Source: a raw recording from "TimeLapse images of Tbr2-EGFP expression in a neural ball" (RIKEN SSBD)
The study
Mouse neural balls (spheres of neural tissue) carrying a Tbr2-EGFP reporter were filmed in an array of microwells. Two stage positions, apparently of one run, were deposited: a control and one treated with DAPT, a gamma-secretase inhibitor that blocks Notch signalling. Control vehicle, DAPT dose and time of addition are not recorded.

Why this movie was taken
It appears to be the untreated comparison for the DAPT field. Grey is EGFP fluorescence, reporting Tbr2, a marker of neuron-committed intermediate progenitors. The round wells (a PMMA chip, inferred) have a faint background glow of their own, and the corners are dimmer. Each of 71 frames is a maximum projection of planes 2-9 of a 9-plane focal stack, lightly smoothed, so depth is lost. Contrast is fixed and the same for both movies; there is no registration or bleach correction. Pixel size is unknown. The frame interval is unknown (records conflict: 1 min, 5.2 min or 1 h), so use frame numbers. A small abrupt image change between frames 24 and 25 occurs in both fields; its cause is not recorded, and culture handling is possible.
Question the movie was meant to answer (inferred): where is Tbr2-EGFP signal found in control neural balls, and does its brightness or distribution change over the recording?

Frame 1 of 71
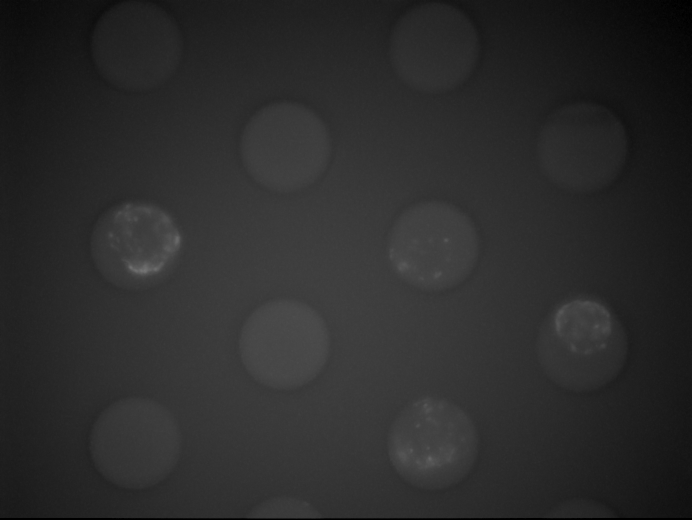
Each neural ball is a sphere of mouse neural tissue in which dividing progenitors probably sit alongside their more committed daughters. In developing cortex, radial glia keep themselves undifferentiated through Notch signalling: gamma-secretase frees the Notch intracellular domain, which induces Hes genes that hold back proneural factors. Cells that escape this signal can switch on Tbr2 and become intermediate progenitors, which usually divide once or twice to make neurons. EGFP outlasts Tbr2: in Tbr2-GFP mouse cortex, young neurons inherit it passively [PMC8313239], so the reporter may mark them here too. The DAPT field blocks Notch cleavage; this control shows how Tbr2 expression behaves with the pathway presumably intact.

The balls have already begun making Tbr2-lineage cells, and they differ in how many. Four wells clearly hold EGFP-positive cells. In the left ball (close-up), they form a broken peripheral band with dense clusters along two stretches, and the compact right-hand ball has a similar ring. The lower central ball has a broad band of positive cells low on its face and a group at its top, with about as much total signal as the ring-bearing balls; the upper central ball carries only a few. The peripheral bias suggests that committed cells gather near the surface, although projecting a sphere can itself brighten its rim. The remaining wells show only an even glow, so they are either empty or hold tissue without detectable reporter.

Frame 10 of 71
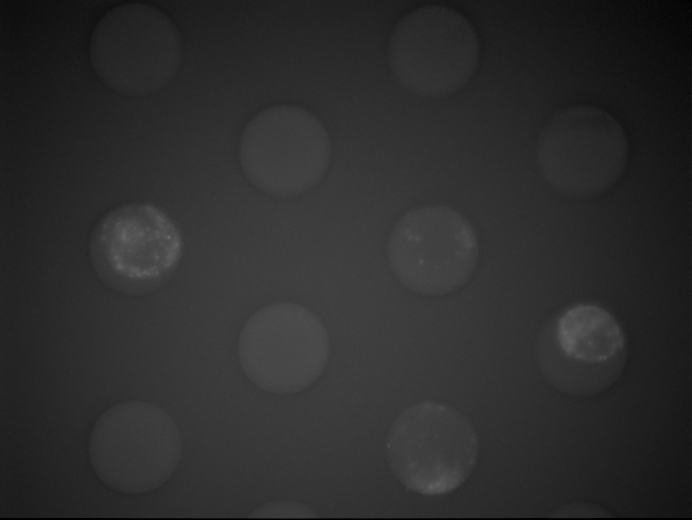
The balls are probably turning or shifting in their wells, so Tbr2-lineage cells are moved as groups faster than their identity is likely to change. In the upper central ball, the EGFP-positive cells at the lower left are replaced by a cluster at the right edge by frame 3. That cluster slides down to the lower right by 4-6, then back up by 7-10 as a second group appears at the upper left. The lower central ball's cells crowd into a dense arc along its lower left margin at 2-6, then blur into a hazy patch at its lower edge, while its top group drifts counterclockwise. The left ball keeps a clustered rim as signal also spreads across its face. Cell migration could contribute, but whole-ball rotation explains coordinated shifts more simply; whether currents, handling or the tissue itself drives it is unknown.

Total reporter signal separates the balls. It stays flat in both central balls, so turning alone barely alters it, but rises by about half in the left and right-hand balls as their outlines widen slightly. More cells switching on Tbr2, or more EGFP per cell, therefore explains those two better than a reporter-rich side turning toward the objective. Rim clusters remain poor evidence for a fixed peripheral zone.

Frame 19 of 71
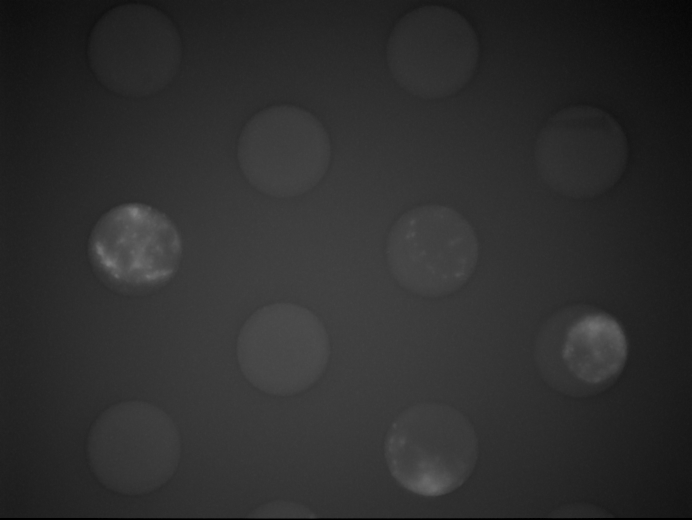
Whole-ball movement continues to rearrange the Tbr2-lineage cells, while reporter signal builds up in three balls. The left ball shifts to the left and lower side of its well at frame 12, jumps back by 13 with a different face showing, then displays dense patches at its top and lower margins as its outline widens to nearly fill the well. Its total EGFP rises by about 70%, roughly three times its gain in projected area, so enlargement alone is unlikely to account for it. The right-hand ball stays at the top of its well until about frame 16, then shifts to the right side and its brightest margin passes clockwise from left to top. Its signal rises by about 30% without a step at that turn.

The lower central ball's hazy patch stays at the lower edge and brightens, raising its previously flat signal by about 40%, while a few cells appear along its left side. Local Tbr2 activation or accumulating stable EGFP is plausible, though a focus change could contribute. The upper central ball only reshuffles its sparse cells, with no gain in signal. Reporter-negative wells stay unchanged, arguing against a general rise in illumination.

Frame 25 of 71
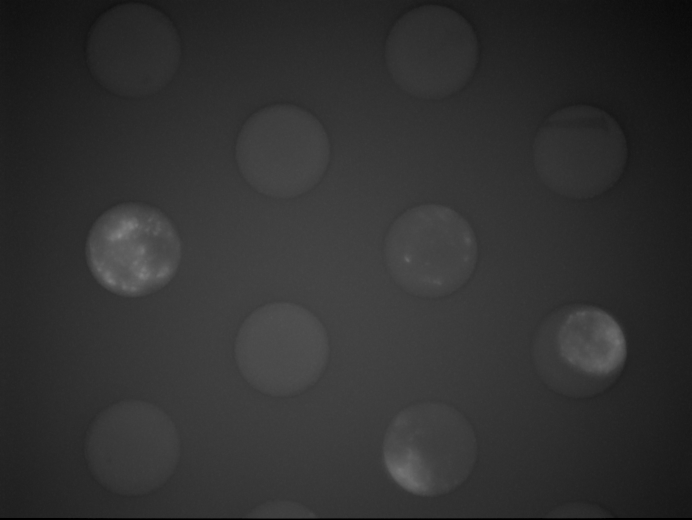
The neural balls keep carrying their Tbr2-lineage cells around, and two of them now turn in a recognisable direction. In the lower central ball, the EGFP-rich patch slides steadily from the bottom to the lower left as the cells ahead of it move up the left side and blur. This coordinated shift fits slow clockwise turning in the plane of view, so the patch is probably a reporter-rich sector of the ball, and its total signal creeps up only slightly. The right-hand ball's brightest margin likewise passes from top to right.

The left ball closes the gap at the lower edge of its well between frames 19 and 20, too abruptly for growth alone; settling or turning is likelier. Its clusters then reshuffle without a consistent direction, through tumbling or internal cell movement, yet its total signal keeps climbing by about a quarter, which points to continuing Tbr2 activation or EGFP build-up beneath the reshuffling. The upper central ball still shows only a few positive cells and no rise, so it has no sustained recruitment. At frame 25 background and empty wells brighten together in one step, so that extra brightness says nothing about Tbr2.

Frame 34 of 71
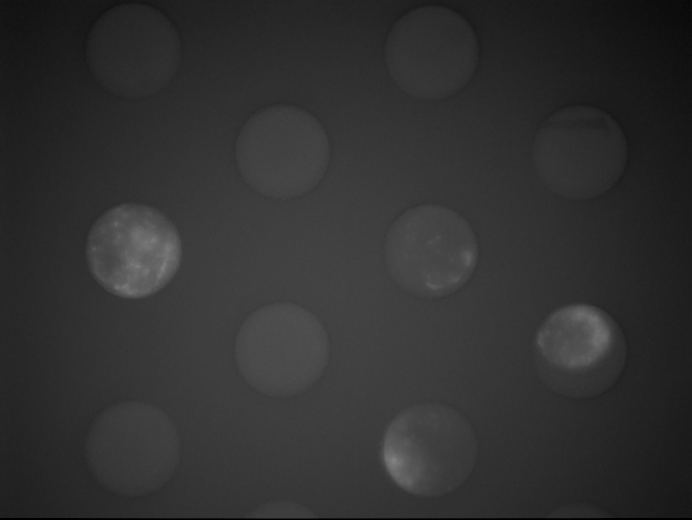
The balls keep turning while their unequal allocation of Tbr2-lineage cells largely persists. In the upper central ball, positive cells fade to a faint haze at frame 29, return as distinct points at the left by 31, and are carried counterclockwise along the lower margin to the lower right by 33-34. Cells rolling through the sharply imaged depth explain this better than Tbr2 switching on and off, because stable EGFP should not disappear and return so quickly. Its total signal does not dip at 29 but begins, from about frame 30, the first rise seen in this ball, so some new Tbr2 expression is probably starting.

The right-hand ball moves from the right side of its well toward the top, and its brightest margin swings from right to upper right, so the clockwise turning I described was not sustained. Its signal levels off by about 28. A dense margin still opposes a side of sparse, distinct cells. The lower central ball's patch creeps only slightly up the left side, leaving the opposite side nearly negative. Lateral inhibition alone would favour finely interspersed fates, so these broad sectors probably also reflect regional differences in progenitors or cell sorting. The left ball's clusters blend into a finer mesh, yet its total signal gains about a sixth.

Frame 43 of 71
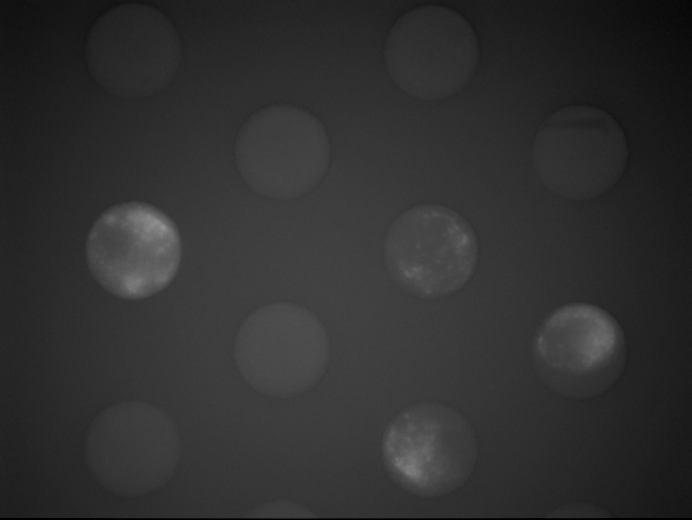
The lower central ball is probably rolling its reporter-rich side into view, which shows that the earlier hazy edge patch was a broad sector of many Tbr2-lineage cells. From frame 37, separate positive cells resolve at the left margin, and by 43 they spread over nearly half the face while the opposite side stays almost negative. The gradual advance of a whole group favours rolling over inward migration. Its total signal also rises by over a third, levelling off by about 41; new Tbr2 expression could add to this, but so could hidden cells coming into view.

The upper central ball loses its lower-right arc by frame 35, then shows more positive cells from 39, ending with groups at the lower left and upper right. Turning explains the reshuffling, but its total signal roughly doubles, whereas its earlier turning left the total flat. New Tbr2 cells or accumulating EGFP is therefore likely, so sparse labelling here is not fixed.

In the right-hand ball, the dense margin moves down the right side and broadens by 41, again opposing a dimmer region, with no change in total. The left ball's mesh gathers into upper-right and lower clusters through tumbling, on top of a further 15% rise in signal.

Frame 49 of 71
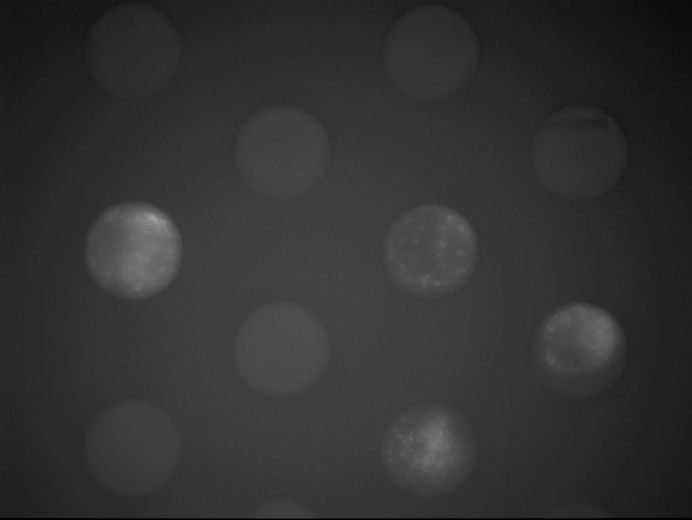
The lower central ball keeps rolling and carries its Tbr2-lineage sector toward the middle of the visible face. The dense group leaves the lower-left margin by frames 45-46 and is centred by 49, while the cells behind it become sparser and the leading side stays nearly negative. Total signal stays flat throughout, and new Tbr2 expression spreading inward should have raised it and left the margin bright, so this strengthens the case for rolling, although collective migration would look similar.

The upper central ball turns counterclockwise: its upper-right group climbs toward the top by 46-47 as its lower-left group spreads along the bottom. Only at 48-49 does the upper group loosen into separate positive cells across the face, by dispersal or a change of view. Meanwhile its total signal rises by about half, so this ball is probably still gaining Tbr2-lineage cells or EGFP. The spaced pattern is compatible with lateral inhibition but does not demonstrate it.

The right-hand ball turns only slightly and its total is steady, so its reporter-rich side still opposes a dim region bordered by a few cells. The left ball's lower cluster blurs into diffuse signal, probably as cells move in depth, but its total still gains about 10%.

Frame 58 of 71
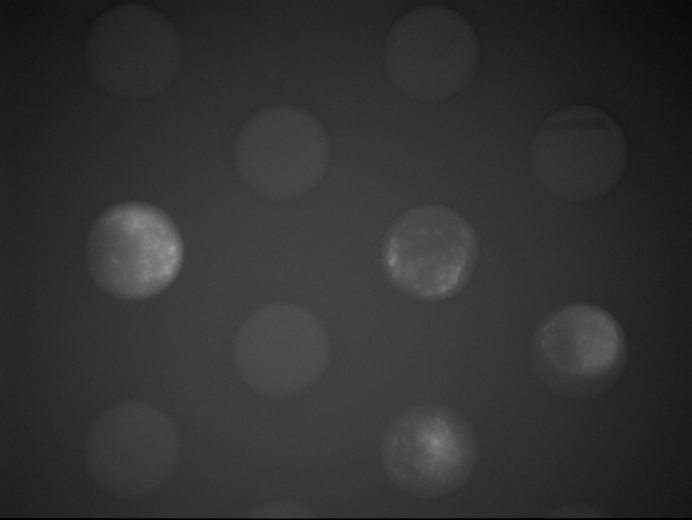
The neural balls' Tbr2-lineage cells now look regionally grouped in all four. The upper central ball rearranges quickly, its scattered cells giving way to a lower-left arc by frame 51 and a U along the left, lower and right sides by 52-53. So fast a coordinated change favours turning over dispersal or new fate decisions. The U then largely holds to 58 while its sides become denser, and the ball's total signal climbs by about two thirds. The climb is smooth through the fast turn as well as the steady phase, so recruitment or EGFP accumulation is a better explanation than a small roll or focus shift.

The right-hand ball turns clockwise: left-margin cells climb as the dense sector moves from upper right to right. By 57-58 a distinct border separates reporter-rich and reporter-poor halves, perhaps reflecting differing progenitor domains or fused aggregates.

The lower central ball's roll slows, its dense sector staying near the middle and blurring. Neither of these two balls gains total signal. In the left ball, distinct cells resolve on the right by 58, probably through turning, while its total rises by a further 10%, slower than at first.

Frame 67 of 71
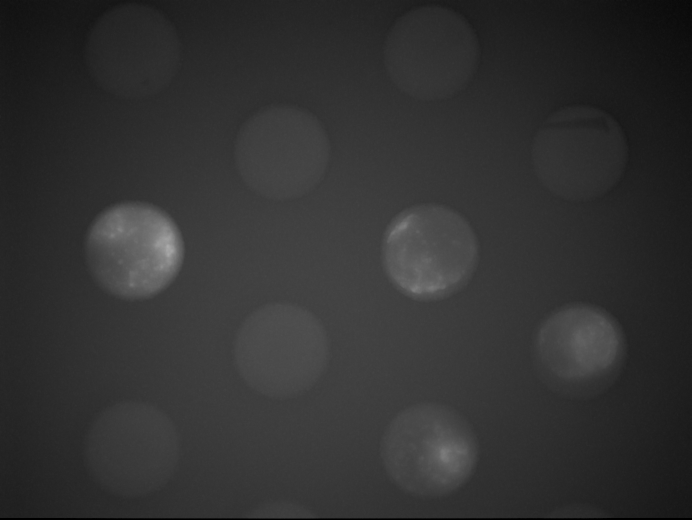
The balls go on turning, but turning does not account for the upper central ball's growing signal. Its U of Tbr2-lineage cells shifts clockwise: the left arm climbs to the upper left by frames 63-65, the lower-right arm slides to the bottom, and the right side empties by 67. A shift of the same cells should leave the total much as it was, yet total EGFP rises by well over a third, continuing its earlier climb. The pattern therefore moves by rotation while new Tbr2-lineage cells, or more EGFP in existing ones, probably add to it.

The lower central ball's dense sector drifts right of centre, becoming more compact, and leaves sparse cells behind, with total signal flat. It has thus crossed from the left margin over much of the face as a group, as expected for a persistent reporter-rich territory carried by rolling, though collective migration remains possible.

The right-hand ball keeps its rich and poor halves despite a softer border, so this regional difference outlasts small rolls. In the left ball, the right-side cluster becomes dense and persists while another resolves at the upper left where the tissue was dim, probably rolling into view. Its total gains only about 7%, a slowing rise.

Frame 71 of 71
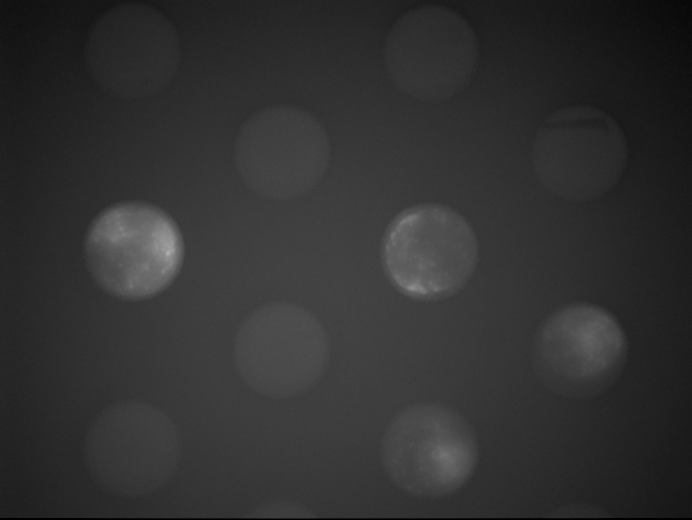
The neural balls end the recording still moving, with Tbr2-lineage cells held in regional groups. In the upper central ball, the upper-left and bottom groups creep clockwise and extend along the left margin by frame 71, while the right side stays sparse; turning explains the shift, but total signal rises by another 15%. The right-hand ball shifts toward the right side of its well by frame 69 and its cells blur, yet its reporter-rich half still opposes a dim one. The lower central ball's dense sector hardly moves but softens, probably as it leaves sharp focus. The left ball keeps its right-side cluster.

Across the movie, the distribution of EGFP changes mainly because the balls move, but its amount changes too. Total signal above the well glow rises nearly sixfold in the left ball, early and then more slowly; the upper central ball climbs from barely detectable only after about frame 30; the right-hand and lower central balls little more than double, then level off. Gradual Tbr2 activation or EGFP accumulation, on different schedules, is the likeliest cause, helped by growth. A Notch effect in the DAPT field would be better judged from whole-ball signal than from cluster positions.

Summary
Neural balls are probably mixtures of progenitors and their committed daughters. In developing cortex, Notch signalling holds radial glia undifferentiated, and cells escaping it can switch on Tbr2 and become intermediate progenitors. Their young neurons inherit GFP from them [PMC8313239]. Four balls already contain EGFP-positive cells at frame 1: the left and right-hand balls as peripheral rings, the lower central ball as a broad band, the upper central ball as a few cells.

Two things then happen together. The balls move, probably turning as wholes. The lower central ball's reporter-rich sector slides from the lower edge (19) to the left (34-43), the middle (46-58) and right of centre (62-71). The upper central ball's cells form a U by 52-58, which shifts clockwise by 67-71. The right-hand ball shows distinct reporter-rich and reporter-poor halves at 57-58, softer by 71. Meanwhile total EGFP rises: nearly sixfold in the left ball, from barely detectable in the upper central ball after about frame 30, and a little over twofold in the other two before levelling off (right-hand by 28, lower central by 41).

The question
Largely answered. EGFP lies in four balls, unevenly, as rim clusters, bands and isolated cells at first (1) and later often in broad sectors (43, 58, 71). Its visible distribution changes repeatedly, mostly because the balls appear to turn (30-34, 43-49, 52-53, 58-67).

Brightness also increases, beyond the well glow. Empty wells change little apart from one small field-wide step at 25. Turning is an unlikely cause: the upper central total stays flat through repeated reshuffling (1-28), then climbs smoothly, and the left total shows no jump when that ball tumbles (12-13). Growth helps, but the left ball's projected area does not quite double. More Tbr2-lineage cells, or more EGFP per cell, is likely; these views cannot say which, and no rate can be given without a frame interval. Blurring in the right-hand and lower central balls could mask some late gain.

In the DAPT field, six balls brighten slowly to about frame 30, then steeply from about 33-35, to peaks roughly 7 to 28 times their start; three dim strongly near the end. This fits release from Notch, but with one field each and no record of when DAPT was added, it is not proof.

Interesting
1. Persistent reporter-rich territories. The lower central ball (19-71) and right-hand ball (34-71) keep dense sectors opposite sparse ones. These could be regional progenitor domains, clonal patches, sorted cells or fused aggregates. I am fairly sure of the asymmetry, unsure of its cause. Multicolour clonal labelling and staining for Pax6, Tbr2 and Tbr1 would test this.

2. Turning balls. Groups of cells move together in differing directions in separate wells. Cilia, cell traction, uneven growth or fluid flow could drive this; in mammary spheroids embedded in matrix, collective cell migration turns the whole sphere [PMC10039078]. I am fairly confident of turning, but not of an active cause. Surface beads with 3D tracking, fixed balls as controls, and cilia or myosin inhibition would distinguish these.

3. Unequal schedules of reporter gain. The left ball rises from the start, the upper central ball only after about 30, while the other two level off. Local progenitor state, ball size or Notch tone could set the timing; I am confident of the differing time courses, unsure of the cause. Outlines also enlarge (left fills its well by 20; right-hand widens to about 53). Brightfield volumes, a nuclear label, EdU and a short-lived reporter would separate growth, new Tbr2 cells and EGFP build-up.

